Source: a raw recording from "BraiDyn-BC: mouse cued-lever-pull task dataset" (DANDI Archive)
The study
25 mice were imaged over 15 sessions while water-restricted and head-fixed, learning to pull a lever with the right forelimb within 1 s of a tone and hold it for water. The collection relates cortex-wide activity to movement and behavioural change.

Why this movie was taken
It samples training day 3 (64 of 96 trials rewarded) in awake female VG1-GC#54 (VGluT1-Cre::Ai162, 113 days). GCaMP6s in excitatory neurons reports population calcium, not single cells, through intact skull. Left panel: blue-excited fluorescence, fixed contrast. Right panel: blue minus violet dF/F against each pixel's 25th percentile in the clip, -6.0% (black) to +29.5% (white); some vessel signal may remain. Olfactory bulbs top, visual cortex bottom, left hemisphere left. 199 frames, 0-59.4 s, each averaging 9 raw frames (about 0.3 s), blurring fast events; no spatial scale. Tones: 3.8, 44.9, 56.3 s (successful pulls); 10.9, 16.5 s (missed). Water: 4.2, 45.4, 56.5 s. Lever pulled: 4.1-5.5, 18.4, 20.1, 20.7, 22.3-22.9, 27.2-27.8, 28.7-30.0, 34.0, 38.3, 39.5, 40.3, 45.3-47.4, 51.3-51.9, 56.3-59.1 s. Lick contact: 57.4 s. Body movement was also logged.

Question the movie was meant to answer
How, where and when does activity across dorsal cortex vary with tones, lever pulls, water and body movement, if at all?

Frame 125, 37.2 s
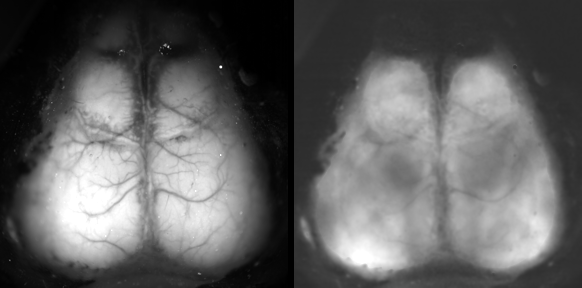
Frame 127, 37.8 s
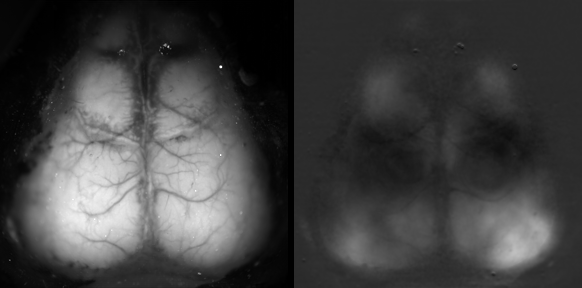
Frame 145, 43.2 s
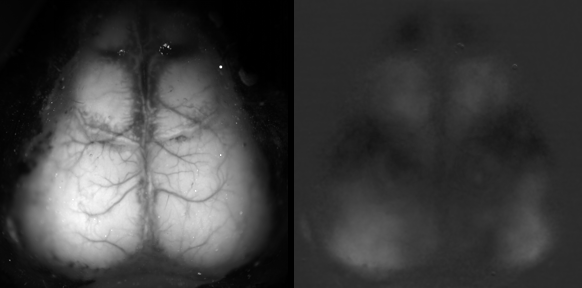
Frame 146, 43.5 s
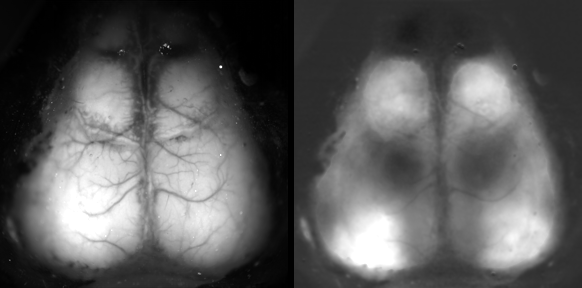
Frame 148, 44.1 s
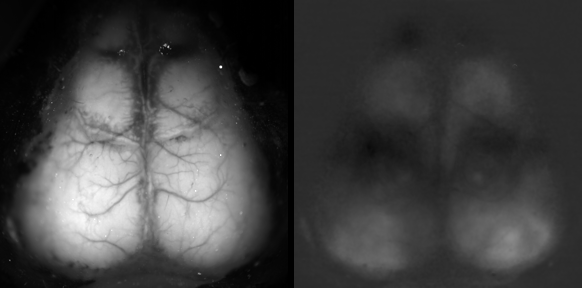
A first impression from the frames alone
Runs of roughly one-per-second cortex-wide bursts in an apparently still mouse during task engagement. Shared frontal-visual bursts recur about once a second at 35.1-37.2 s and 42.6-44.7 s. Similar single bursts come at 1.8, 26.1 and 54.9 s. They rise within one to a few 0.3 s frames, collapse within about 0.6 s and often undershoot, mostly without tone or pull and with low body load. In the notes, whole-cortex signal relates to load at -0.29 here, against 0.65-0.71 in three other awake clips. A drowsy or micro-sleep-like up/down state between trials, in a mouse that still makes rewarded pulls, is my inference. Facial movement, arousal pulses or, less likely given the regional structure, interictal-like events known in some GCaMP lines remain open.

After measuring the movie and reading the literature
Brief cortex-wide flashes in a mostly still mouse
In one minute of a lever-pull session, a mouse's cortex lit up on both sides in 13 brief flashes of about half a second, some in short runs about one second apart, while five other one-minute clips (two from this mouse, three from other mice) had two such flashes in total; the cause could not be tested.

No cause could be tested: pupil, face video, EEG and 30 Hz traces were not available. What can be shown is that this clip differs from the other five. Brief flashes rise over frontal, lateral and visual cortex of both hemispheres; 13 have prominence 7-20% and half-width under 0.9 s, and the other clips have 1, 0, 0, 0 and 1 by the same rule. Power at 0.6-1.67 Hz is 35% of the total here and 2-5% elsewhere. Eleven of 13 lose over half their height within 0.6 s; only 5 of 13 undershoot.

The flashes are most likely tissue signal. The uncorrected blue panel shows 11 by the same rule, the implied violet signal has no fast pulse, and frames shift by at most 0.06 px. Limb cortex rises least (7% against 18% in visual cortex). Outside-brain pixels also rise 9%, probably scattered light.

Runs at 0.9-1.2 s spacing occur from 31.8 to 38.4 s and 42.6 to 44.7 s. Two peaks of the first fall on pulls, and 0.3 s averaging can alias a faster rhythm, so 'once per second' is provisional. Events tend to low-load bins and away from pulls, each only at p=0.07. The negative load correlation holds only for bin maxima; with means it is +0.22, against 0.70-0.79 in the other awake clips.

I favour a low-arousal synchronised state (about 40%). Milder limb-sparing flashes occur in quiet moments of two other clips, maps vary, and many rises are gradual. Against it, the mouse answered the tone just after the 44.7 s burst, and still periods in four other awake clips lack runs.

Interictal-like events of GCaMP lines (about 30%) deserve more weight than the reader gave. Size, width, rate, spacing and bilaterality resemble Steinmetz 2017 (PMC5604087), which notes near-normal task behaviour. But those events were antero-lateral, often absent in visual cortex, and stereotyped. Unlogged facial or eye movement (about 25%) is untested.

The dataset paper states that its animals showed no aberrant short-duration, large-amplitude activity (Fig. S2a,b), a figure I could not see. This is one minute of one of four mice, averaged to 0.3 s: a reason to check that statement, not a refutation. The deciding test is the 30 Hz data of this mouse across sessions, in a prominence-width plot aligned to pupil and face video.

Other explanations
1. Interictal-like events of GCaMP lines, about 30%. For: size (8 of 13 at 10% or more), short width, bilateral extent, rate above 0.1 per s and roughly 1 s spacing fit PMC5604087; near-normal task behaviour in affected mice there; Ai162 carries tTA2 and tetO-GCaMP6s. Against: largest in visual cortex, not antero-lateral; not stereotyped; some gradual rises; heights continuous from small to large; one such event in this mouse at rest, none under anaesthesia; the dataset authors state they saw none. Not tested: LFP.
2. Unlogged behaviour (whisking, blinks, eye movements, sniffing), about 25%. For: only coarse load, lever and lick data were available; frontal plus visual plus lateral activity could follow facial or eye movement. Against: as large as responses around body movement, with low load. Not tested: video.
3. Artefact (lamp flicker, motion, subtraction, blood flow), about 5%. For: outside-brain pixels rise 9% with the events. Against: regional pattern (18% visual, 7% limb) that changes between events, blue-only match, no violet pulse, no frame shift.
4. Aliasing of a faster rhythm by 0.3 s averaging: alters the 'once per second' spacing and the widths, not the existence of the events. Not excluded; independent of 1-3.

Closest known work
Nearest, opened: PMC5604087, Steinmetz 2017. Brief, large (>10% dF/F), bilateral flashes, about 0.1-0.5 per s with 0.5-1 s spacing. Same: amplitude, rate, spacing, extent. Differs: theirs are antero-lateral, weaker or absent in visual cortex, and stereotyped; Ai162 is not in their table; Slc17a7-Cre;Camk2a-tTA;Ai93 was 1 of 5. Left as new: one clip of one VGluT1-Cre::Ai162 mouse with visual- and frontal-weighted, limb-sparing, variable flashes.
Opened in part: PMC7758068, head-fixed mice regularly sleep; haemodynamics and LFP, not cortex-wide calcium bursts.
Abstract only: PMC11209646, wide-field voltage relates positively to arousal; PMC13738511, rest-derived rotations predict lever pulls.
Not available: PMC6086366, Daigle 2018.

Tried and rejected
Motion, saturation, repeated frames and violet-channel origin: tested, not supported. Lamp flicker: unlikely from the regional pattern, though outside-brain pixels rise with the events. Bursts predict the next pull: median delay 2.0 s against 2.7 s by chance, p=0.26. Every burst lacks movement: false, 22.5 and 27.3 s fall on pulls. Clearly negative load correlation: only with bin maxima. Undershoot after each burst: 5 of 13 (my first draft said 4). Frontal lead: seen before the 36.3 s burst (frame 121) but not consistent. A strict one-second clock could not be tested in one minute.

